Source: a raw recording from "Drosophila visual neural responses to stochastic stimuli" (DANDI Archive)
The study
The authors manipulate ion channel expression in single cell types of the fly motion-detection circuit and ask how the timing of excitatory and inhibitory inputs relates to speed tuning. T4 (light edges) and T5 (dark edges) are direction-selective; T4 receives excitation from Mi1 and Tm3 and inhibition from Mi4 and the amacrine cell CT1.

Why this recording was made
It is one of many, from flies with RNAi against the calcium channel cacophony in CT1 and from genetic controls, and was not chosen for what it shows. A living female's optic lobe is imaged by two-photon microscopy (930 nm); T4 and T5 carry GCaMP6f, brighter as calcium rises. Left: fluorescence, fixed contrast. Right: dF/F against each pixel's 25th percentile in the clip, -36.8% (black) to +419.8% (white), dim pixels damped. 195 frames, each averaging 4 raw frames (about 0.31 s), cover 0 to 59.69 s at the stated 13 Hz (the series header says 3 Hz, taken as an error); only raw frames 1-780 of 12762. Frames appear already motion-corrected, so black margins and jumps may occur; stripes or uniform flicker are probably stray stimulus light. Stimuli included random gratings, but what was shown when is not stored. Scale not recorded.
Question: where and when, if at all, does T4/T5 calcium signal change during this minute?

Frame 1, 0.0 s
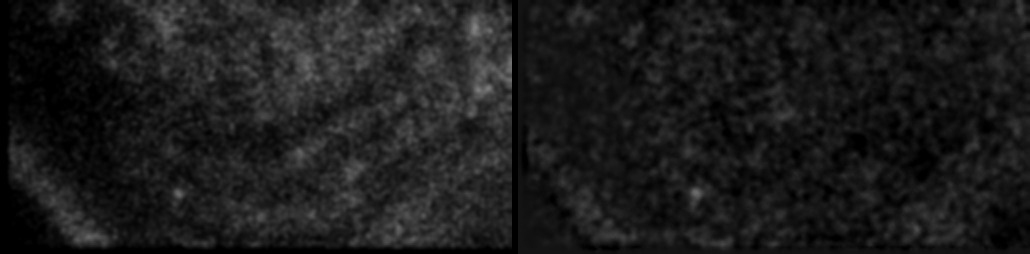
T4 and T5 neurons, the fly's first strongly direction-selective cells, fill this neuropil with GCaMP6f. T4 dendrites in the medulla compare light-edge signals from neighbouring points in visual space, T5 dendrites in the lobula do the same for dark edges, and both send axons to the four lobula plate layers, each tuned to one of four directions (PMC5582866). In T4, excitation from Mi1 and Tm3 meets inhibition from Mi4 and CT1, and the relative timing of these inputs should help set which speeds drive the cell best. Knocking down cacophony in CT1 should reduce calcium entry at its release sites and so weaken its inhibition. The recording's label places this fly in the CT1 knockdown group, but how far the channel was reduced is not reported.

At the start the population is near its resting level. Dim, diffuse fluorescence forms broad bands of neurites separated by darker strips, probably different layers or neuropils, though I cannot assign them securely. The dF/F map is almost uniformly low, including in the close-up. One small spot in the lower neuropil and the strip at the lower left edge sit slightly above baseline, which could be weak local calcium, noise or a small shift of the tissue. No coordinated response is visible yet.

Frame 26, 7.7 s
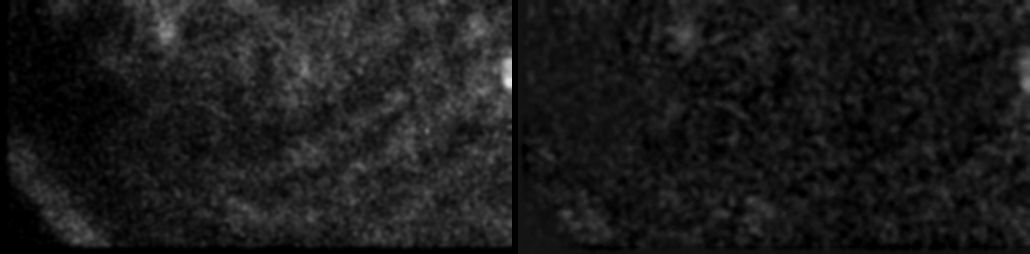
A few T4/T5 neurites change signal one at a time while the population stays near baseline. In the half of the neuropil away from the lower-left strip, a faint, broad rise peaks at 0.6-0.9 s and is largely gone by 2 s. A thin oblique process there, and the tissue at the lower right corner, rise with it but stay brighter until about 4.3 s and are lost or nearly so by 5.2 s. GCaMP6f usually decays within about a second, so calcium probably entered this process repeatedly or for a prolonged time, although slight axial movement could also carry a thin neurite in and out of focus.

A spot near the upper margin is modestly raised from about 2.5 s and persists. Another, cut off by the right edge, appears by 6.5 s and is brightest at 7.1-7.4 s, the strongest rise so far. These staggered changes would fit local input or spontaneous activity in a few cells, rather than motion driving a whole layer. The small spot seen at the start fades over the first 0.6 s, so it was not a sustained response.

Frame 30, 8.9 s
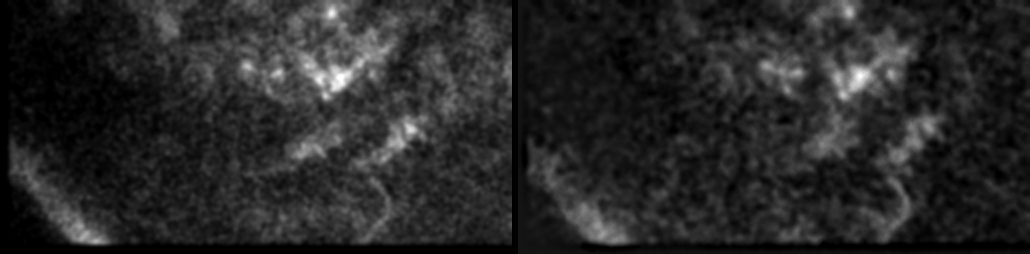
T4/T5 neurons now give their first coordinated response: calcium rises in several separate groups of neurites within about a second, unlike the isolated flickers before. The lower-left strip leads at 8.0 s, a cluster in the upper neuropil follows at 8.3 s, and by 8.9 s a neighbouring V-shaped patch is brightest while two oblique bands below it have brightened. A thin curved process, probably a single neurite, appears at 8.6 s and strengthens.

Light-edge or dark-edge motion was probably driving enough excitatory input to overcome inhibition in these cells. The stagger would fit a pattern crossing neighbouring receptive fields, or different direction-tuned groups being recruited, but the stimulus is unknown. Stray light would not pick out such patches; focus shift could help reveal the thin process, but hardly explains the widespread rise.

The right-edge spot largely vanished within 0.3 s, so its earlier rise may partly have been tissue movement rather than calcium.

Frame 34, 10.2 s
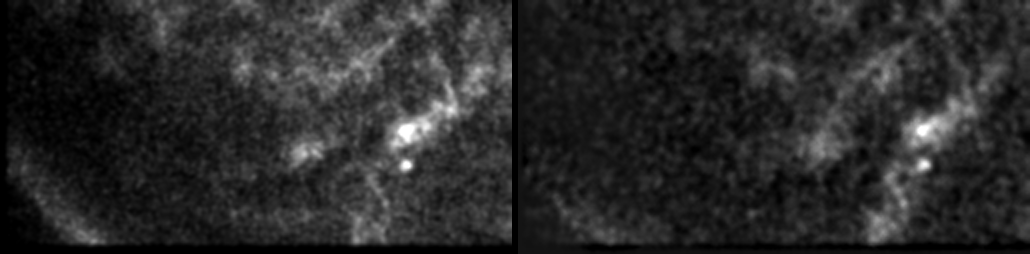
T4/T5 activity now shifts from one group of neurites to another rather than ending everywhere at once. The lower-left strip fades steadily from 8.9 s. The V-shaped patch and the upper cluster beside it stay strong until 9.5 s, dim sharply by 9.8 s and are weak at 10.2 s, a fall fast enough for GCaMP6f once calcium entry stops. The oblique band nearer the right edge instead brightens throughout and extends outward along its length, while its neighbour flares mainly at 9.8 s.

Excitation has probably moved to cells viewing other points in space, or to cells tuned to another direction; without the stimulus record these cannot be separated.

The curved process peaks near 9.5 s, and a second branch joins it at the lower margin. A thin neurite meets the active band from above by 9.8 s, and a compact spot below it strengthens by 10.2 s, perhaps a varicosity or a neurite seen end-on. A slight focus change could contribute to these fine structures.

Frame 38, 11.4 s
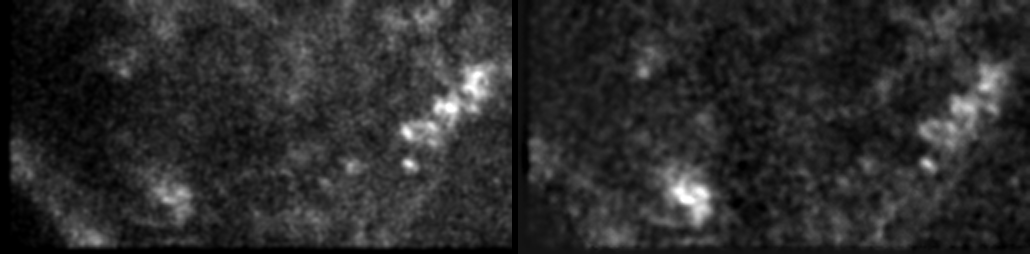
T4/T5 activity keeps travelling along one group of neurites, then starts in a separate place. In the oblique band nearer the right edge, calcium stays high for the whole interval while its peak moves outward. The inner end dominates at 10.2 s, a new patch lights up at the outer end at 10.8 s, and that end is among the brightest by 11.4 s. The band breaks into bead-like clumps, probably arbors or terminals of neighbouring columnar cells. Because these neuropils are retinotopic, the stepwise recruitment would fit an edge crossing successive receptive fields.

The neighbouring oblique band and the curved process decay over about a second, as expected once calcium entry stops.

A cluster near the lower-left strip, quiet until 10.8 s, rises at 11.1 s and is the strongest response by 11.4 s; a weaker spot appears above it. The tissue shifts slightly at this time, so focus may contribute, but the right-hand band stays in view, which favours new calcium entry in different cells.

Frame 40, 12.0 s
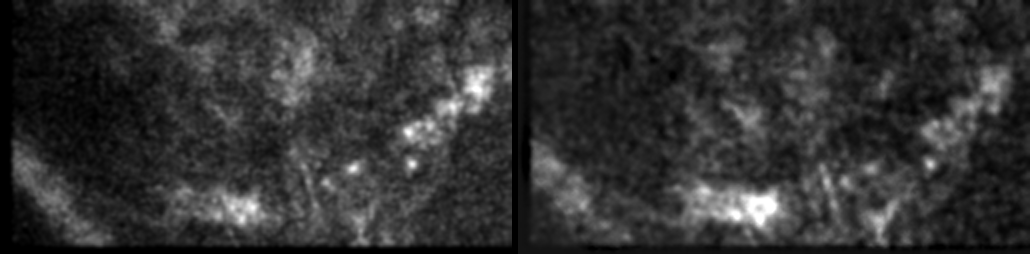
T4/T5 activity now sweeps along a row of neighbouring arbors in about half a second. The cluster near the lower-left strip intensifies by 11.7 s and spreads toward the middle of the neuropil. By 12.0 s its peak sits in arbors beyond the original site, which has dimmed by about half but not emptied, leaving a trail that fits GCaMP6f decay once calcium entry stops. The right-hand band barely shifts, so tissue drift cannot explain this displacement.

A fainter active zone above steps the same way between 11.7 and 12.0 s. The lower-left strip brightens sharply at its outer end at 11.7 s, then farther along as that end dims, so it probably takes part in the response rather than merely moving. An edge crossing successive columns would probably produce such parallel progressions, with dendrites and axon terminals possibly active in separate layers.

The right-hand band decays slowly, perhaps with some continuing input. Two thin, parallel processes between the active regions appear at 11.7 s and persist. They may be axons carrying calcium signals, though a focus change could also reveal them.

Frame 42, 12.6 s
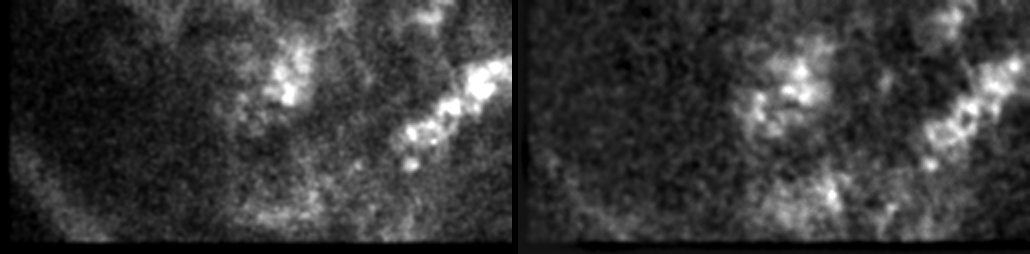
T4/T5 activity keeps advancing through two facing groups of arbors, so the sweep continues beyond the lower cluster. In the lower group, the peak shifts farther toward the middle of the neuropil at 12.3 s, then becomes weaker and more diffuse by 12.6 s. The faint zone above it flares into bead-like arbors at 12.3 s, and by 12.6 s neighbouring arbors in the same direction are strongest while the first ones fade. Such linked progressions probably reflect one moving pattern read out by dendrites and axon terminals of corresponding columns, though the two groups could also be different T4 and T5 populations.

Each lower site loses about half its signal every 0.3 s once its turn has passed, a pace plausible for GCaMP6f after calcium entry stops and one that shows the drive to each column was brief.

The lower-left strip falls toward baseline, whereas the right-hand band strengthens and reaches the right edge, so it was receiving renewed input rather than simply decaying. The spot below it peaks at 12.3 s, and a patch near the upper margin brightens by 12.6 s.

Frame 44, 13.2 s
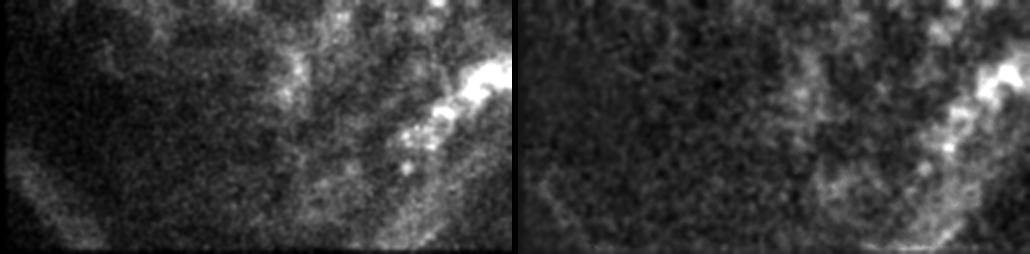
The linked sweep through the two facing groups of T4/T5 arbors is now dying out, while activity in the right-hand band concentrates at its outer end. In the upper group, the arbors recruited first keep about a third of their peak signal at 12.9 s and are near baseline by 13.2 s, when the later ones still hold nearly half of theirs. The lower group shrinks to one patch on its leading side, then to a faint haze. This first-on, first-off order fits a pattern leaving successive receptive fields, with GCaMP6f decaying once calcium entry stops.

In the right-hand band, the outer end intensifies at both steps, the spot below fades throughout and the inner end dims by 13.2 s, so excitation is probably still moving outward there.

A diffuse strip running parallel to this band brightens from 12.9 s. It could be another neurite layer starting to respond, but its sharp outer border and thin bright rim appear as the tissue shifts, so movement or a focus change probably contributes.

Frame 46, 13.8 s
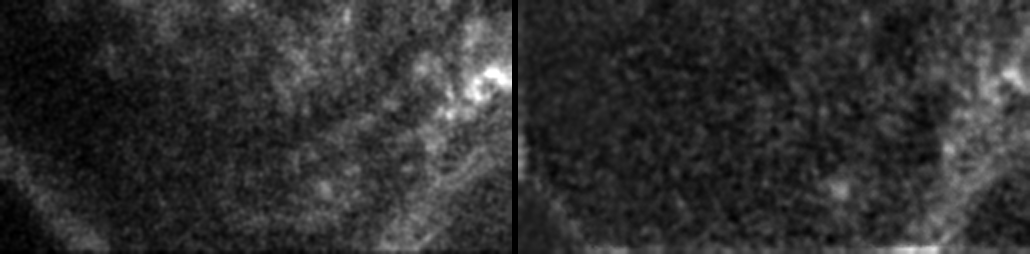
The T4/T5 population is returning toward rest, with calcium clearing last where it rose last. In the right-hand band, the inner arbors lose about half of their signal between 13.2 and 13.5 s and the middle ones a third, while the outer end stays bright until then and drops clearly by 13.8 s. This inner-to-outer order repeats the order of recruitment, as expected if excitation left successive columns and GCaMP6f then decayed. The pattern may have ended or moved to cells beyond the right edge. The last arbors of the upper group, and the patch near the upper margin, fade to a weak trace by 13.5 s and are close to baseline by 13.8 s.

One compact spot stands out at 13.5 s within the fading haze of the lower group and weakens by 13.8 s, perhaps a late-active varicosity or a neurite brought into focus.

The strip beside the band stays modestly raised without spreading. The lower-left strip gains a similar thin rim as its outer edge moves outward, and the strip itself is no brighter than before, so displacement explains this rim better than a new calcium response.

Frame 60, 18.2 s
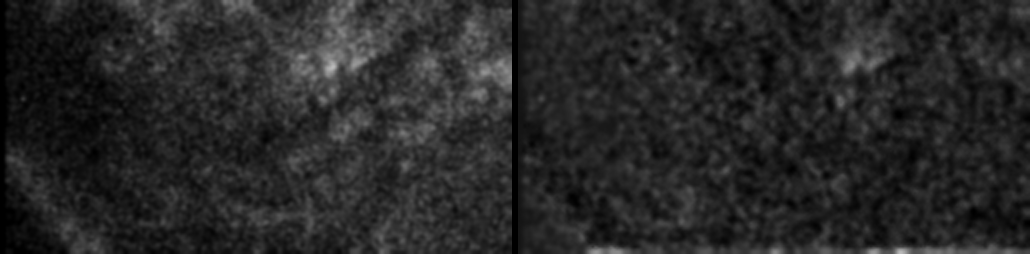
The T4/T5 population finishes its response with a brief second rise, rests for about a second, then begins to respond somewhere new. Calcium in the right-hand band climbs again by 14.5 s in several short, separate processes, so the drop at 13.8 s was not the end of its input as I suggested. By 16.0 s only two short processes stand out there, and by 17.5 s the band is at baseline. Residual excitation was probably reaching a few cells after most neighbours had lost theirs, though the tissue shifts meanwhile and focus may select which neurites show. The compact spot in the lower group also dwindles after 15.4 s.

The strip beside the band disappears by 16.0 s as the tissue moves, which further supports displacement over calcium.

At 18.2 s a cluster of arbors in the upper neuropil brightens modestly while the right-hand band stays quiet. This local rise probably marks new excitation reaching different columns, but one time point cannot show whether it will spread.

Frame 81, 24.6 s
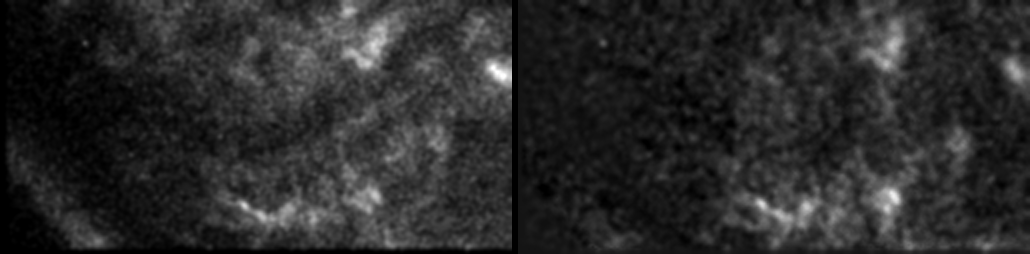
The T4/T5 population enters a second bout of activity that ends in a sweep through the lower arbors. The upper cluster strengthens by 19.1 s, then fades as a hooked process and an arch beside it light up in the lower neuropil by 21.5 s; both are strongest near 22-23 s. A compact site beside the lower-left strip flares at 23.4 s. By 24.0 s the peak has jumped to arbors nearer the middle, which stay active at 24.3 s, and by 24.6 s a row beyond them is strongest while the first site is silent. This stepwise advance runs the same way as the lower sweep near 12 s and would fit a pattern crossing successive receptive fields; the jump at 24.0 s suggests that some columns between were not driven or lie outside the focal plane.

The upper cluster rises smoothly to 22.2 s, falls by 23.1 s and climbs again by 24.6 s. Each change takes about a second, as expected of calcium, and the tissue hardly moves, so focus is an unlikely cause.

A bright spot near the right edge, slightly inside the earlier edge spot, appears by 19.1 s and persists, through prolonged calcium entry or a bright neurite moved into view.

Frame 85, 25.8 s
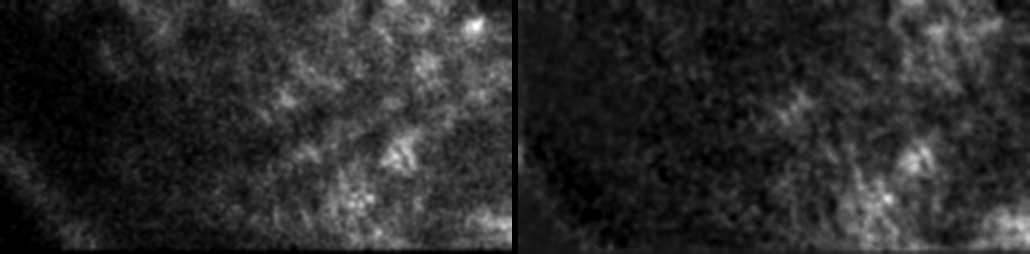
The T4/T5 population hands activity to new groups of arbors, while some lower arbors stay active throughout. The lower row fades to haze by 24.9 s just as the compact site beyond its far end peaks, so the sweep has reached it. That site stays bright until 25.2 s, then gives way to a broader cluster by 25.8 s. A neighbouring oblique patch strengthens from 24.9 s and persists, probably with continuing excitation. Arbors at the lower right corner brighten from 24.9 s and are still rising at 25.8 s.

In the upper neuropil, the first cluster weakens as an adjacent patch flares at 24.9 s; the peak then shifts toward the lower-left strip by 25.2 s and fades. Separate arbors nearer the upper right brighten as this happens and are strongest at 25.5-25.8 s. Activity therefore spreads in two directions, so one shared edge need not explain both; a grating with several edges, or cells of different direction preference, could.

The right-edge spot nearly vanishes between 24.9 and 25.2 s, while its surroundings hardly move, so its calcium or focus changed abruptly.

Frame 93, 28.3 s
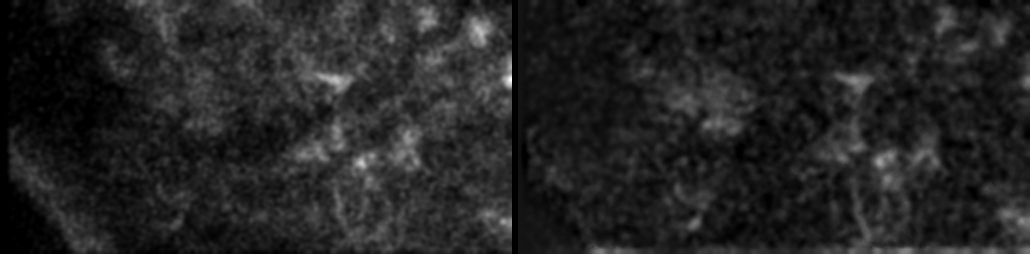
The T4/T5 population winds down one set of responses, then recruits new arbors in the upper neuropil. The lower cluster thins to haze by 26.8 s, and the upper right-hand activity fades mostly by 27.1 s, as expected for GCaMP6f once calcium entry stops. The oblique patch outlasts them, contracting to a short row of clumps still active at 28.3 s, probably with continuing input to a few cells.

At 28.0 s a wedge-shaped process and a broad, faint patch nearer the lower-left strip appear in the upper neuropil, and the patch strengthens by 28.3 s. Both were absent at 27.4 s in a similar tissue position, which favours new calcium entry, probably in cells viewing other points in space.

Thin neurites below the row are visible from 27.4 s. By 28.3 s a faint stalk runs from the wedge toward the row, perhaps part of one cell's path between layers. Focus change could also reveal such fine processes, and the bright lower-margin line accompanies tissue displacement.

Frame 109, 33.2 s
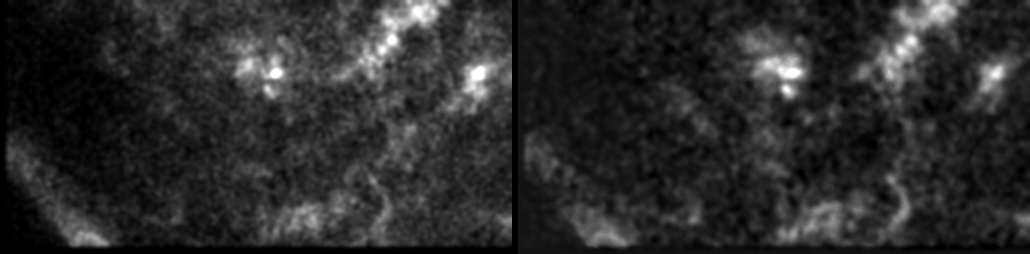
T4/T5 neurons sustain one local response for about three seconds, quieten, then respond together at several sites. The broad upper patch nearer the lower-left strip strengthens steeply by 28.9 s, stays strong through 31.4 s, then weakens and is faint by 32.3 s. That outlasts GCaMP6f's decay, so calcium probably kept entering these arbors under continuing or repeated excitation. A short oblique process nearer the middle flares at 28.6-29.2 s and keeps a weak signal until about 30.8 s, and a lower cluster rises at 31.7 s and sinks again.

From 32.9 s, and fully by 33.2 s, calcium is high in compact spots beside the old patch, in a beaded band reaching the upper margin and in a cluster near the right edge. Lower arbors, the lower-left strip and a thin curved process are also raised. Such broad recruitment within 0.9 s resembles the response near 8.9 s and probably reflects strong visual drive. Slight focus changes may affect the thin process, but hardly explain so many bright arbors.

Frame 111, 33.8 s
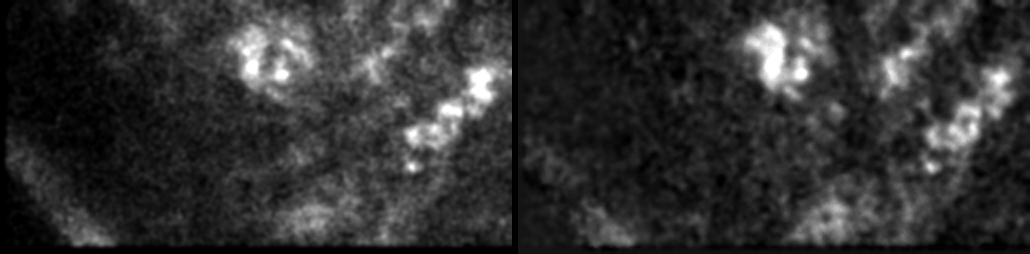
T4/T5 activity now sweeps inward along the right-hand band, recruiting new arbors in about half a second. The cluster near the right edge intensifies at 33.5 s as weaker clumps appear along the band. By 33.8 s these inner clumps have kept rising and approach the brightness of the cluster, which has begun to dim. The beaded band above fades first at the upper margin while its inner end stays active, so both bands shift the same way, probably as one pattern crosses successive columns.

This reverses the outward sweep near 11 s. If these are the same arbors, the band may be a dendritic layer, where T4 or T5 cells of different direction preference intermingle, rather than a single lobula plate layer, but stimulus and layer are unknown.

The upper patch is very bright at 33.5 s, then resolves into clumps around a dimmer centre as its far side strengthens. The lower arbors stay moderately active. The curved process loses its sharp outline within 0.3 s, so focus may contribute there.

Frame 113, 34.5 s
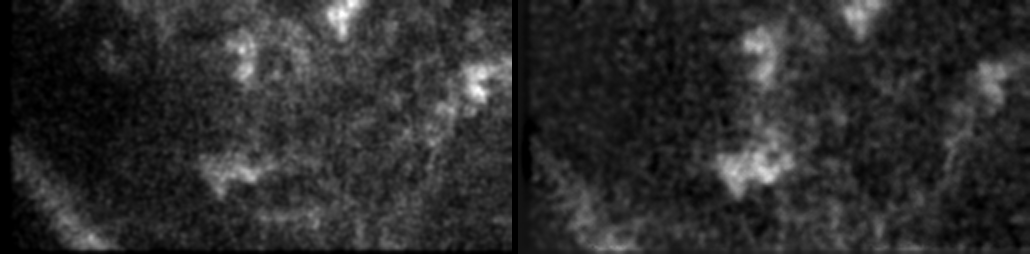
T4/T5 activity now passes to two new groups of arbors as most earlier sites decline. In the middle of the neuropil, a patch at baseline at 33.8 s lights up by 34.2 s. By 34.5 s it is larger and its main activity lies nearer the lower-left strip, while the rest of the tissue stays in place, so new columns were probably recruited. These arbors lie mostly between the two groups that swept near 12 s and overlap them only in part, but they advance in the opposite direction, as the right-hand band does. A wedge at the upper margin also brightens strongly, probably driven by other points in space.

The upper patch dims and keeps only its side nearer the strip. The beaded band is nearly gone by 34.2 s and the lower arbors follow, at a pace plausible for GCaMP6f decay. In the right-hand band, the last-recruited inner clumps fade first while the right-edge cluster persists. This weakens my simple passing-edge account: that cluster may receive continuing drive, or the inner cells only a brief input.

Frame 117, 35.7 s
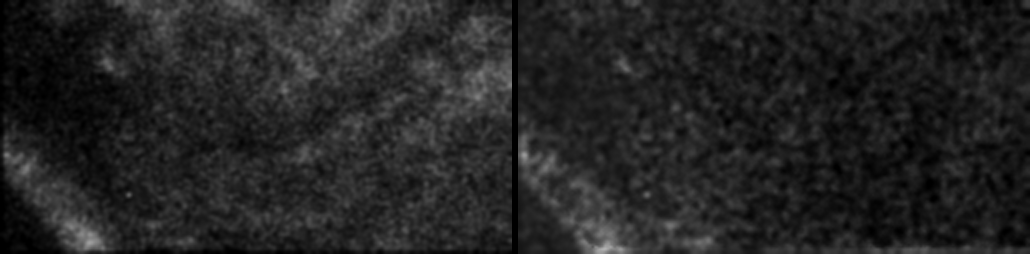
The T4/T5 population completes its inward sweep and then returns almost to rest within about a second. Calcium in the middle patch moves toward the lower-left strip: a second clump appears beyond it at 34.8 s, and by 35.1 s a compact, forked site there is the strongest response while the original patch has nearly emptied. This step is far larger than any tissue shift, so new columns were probably recruited, strengthening the case for a reversal of the 12 s sweep.

The lower-left strip joins as the sweep arrives. Its outer end rises steeply from 34.5 s to a peak at 35.1 s and decays over the next half second, whereas near 12 s that end responded early. A small outward displacement cannot account for such a gain, so calcium probably rose there too, though a focus change could add.

The forked site breaks into faint spots by 35.4 s and is gone by 35.7 s, a fast loss to which focus may contribute. A thin hooked process below it, seen at 35.1 and 35.4 s, could be a neurite of an active cell or one moved into focus. The upper patch fades first, then the wedge, while the right-edge cluster dims more gradually.

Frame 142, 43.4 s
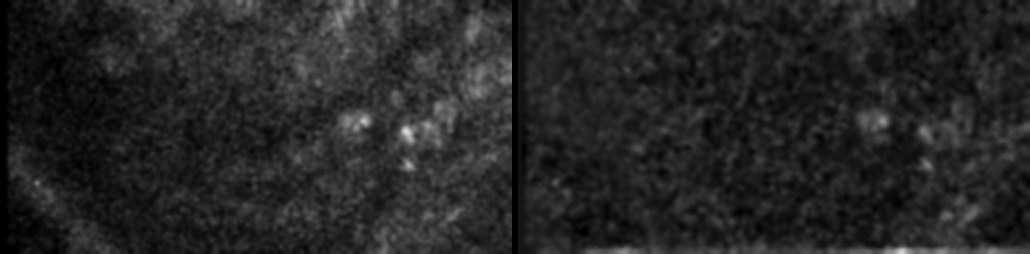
The T4/T5 population stays mostly at rest, with one local response that lasts over two seconds before activity appears at new sites. Calcium rises in an elongated patch of upper arbors by 36.6 s. At 37.2-37.5 s a row of clumps joins it on the side toward the middle of the neuropil and briefly matches it in brightness. These late-joining clumps are largely gone by 38.8 s, while a compact part of the first patch stays bright, fading by 40.9 s and reaching baseline by 42.2 s. That outlasts a single brief GCaMP6f transient, so a few cells probably received repeated or continuing excitation while their neighbours were driven only briefly. The outer right-hand band flickers up modestly at 40.0 s.

After a weak spot lower down at 42.2 s, clumps at the inner part of the right-hand band and the spot below it light up at 42.8 s, and a neighbouring clump joins by 43.4 s. They are probably newly active arbors or varicosities, at sites that responded before.

The lower-left strip dims to its resting level by 36.9 s while its outer edge stays where it was, so its signal was more probably decaying calcium than tissue moving back.

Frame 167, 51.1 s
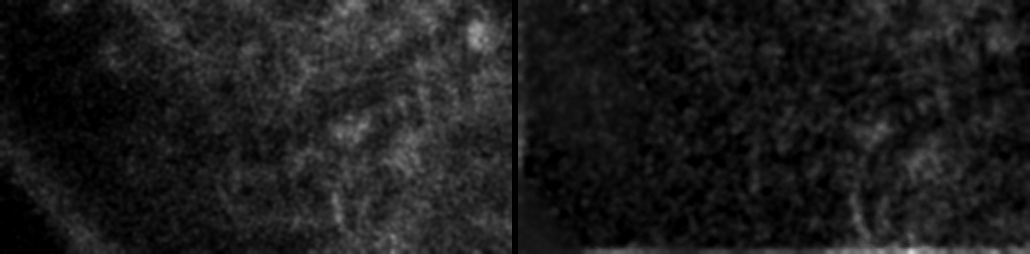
T4/T5 neurons give one small local response and then a broader one that moves across the neuropil. The clumps by the inner right-hand band and a site at the upper margin are strongest at 44.3-44.6 s. They keep their arrangement and the tissue stays in place, so calcium entry is likelier than a focus change. All are near baseline by 45.8 s.

A branched patch in the upper right-hand neuropil responds from 45.5 s and peaks near 46.2 s. Calcium then jumps to an upper middle patch at 46.5 s, to arbors nearer the lower-left strip at 46.8-47.1 s, and still farther that way by 47.4 s, each site fading as the next rises. This runs the same way as the sweep near 34 s and probably reflects a pattern crossing successive receptive fields. Arbors at the lower right corner are raised from 46.2 s, and several thin processes appear, as axons or dendritic stalks of active cells might, though focus could help reveal them.

The response is largely over by 48.3 s. Paired clumps near the earlier inner site rise at 49.8 s; by 51.1 s only modest, diffuse patches and a thin lower process remain, indicating weak drive.

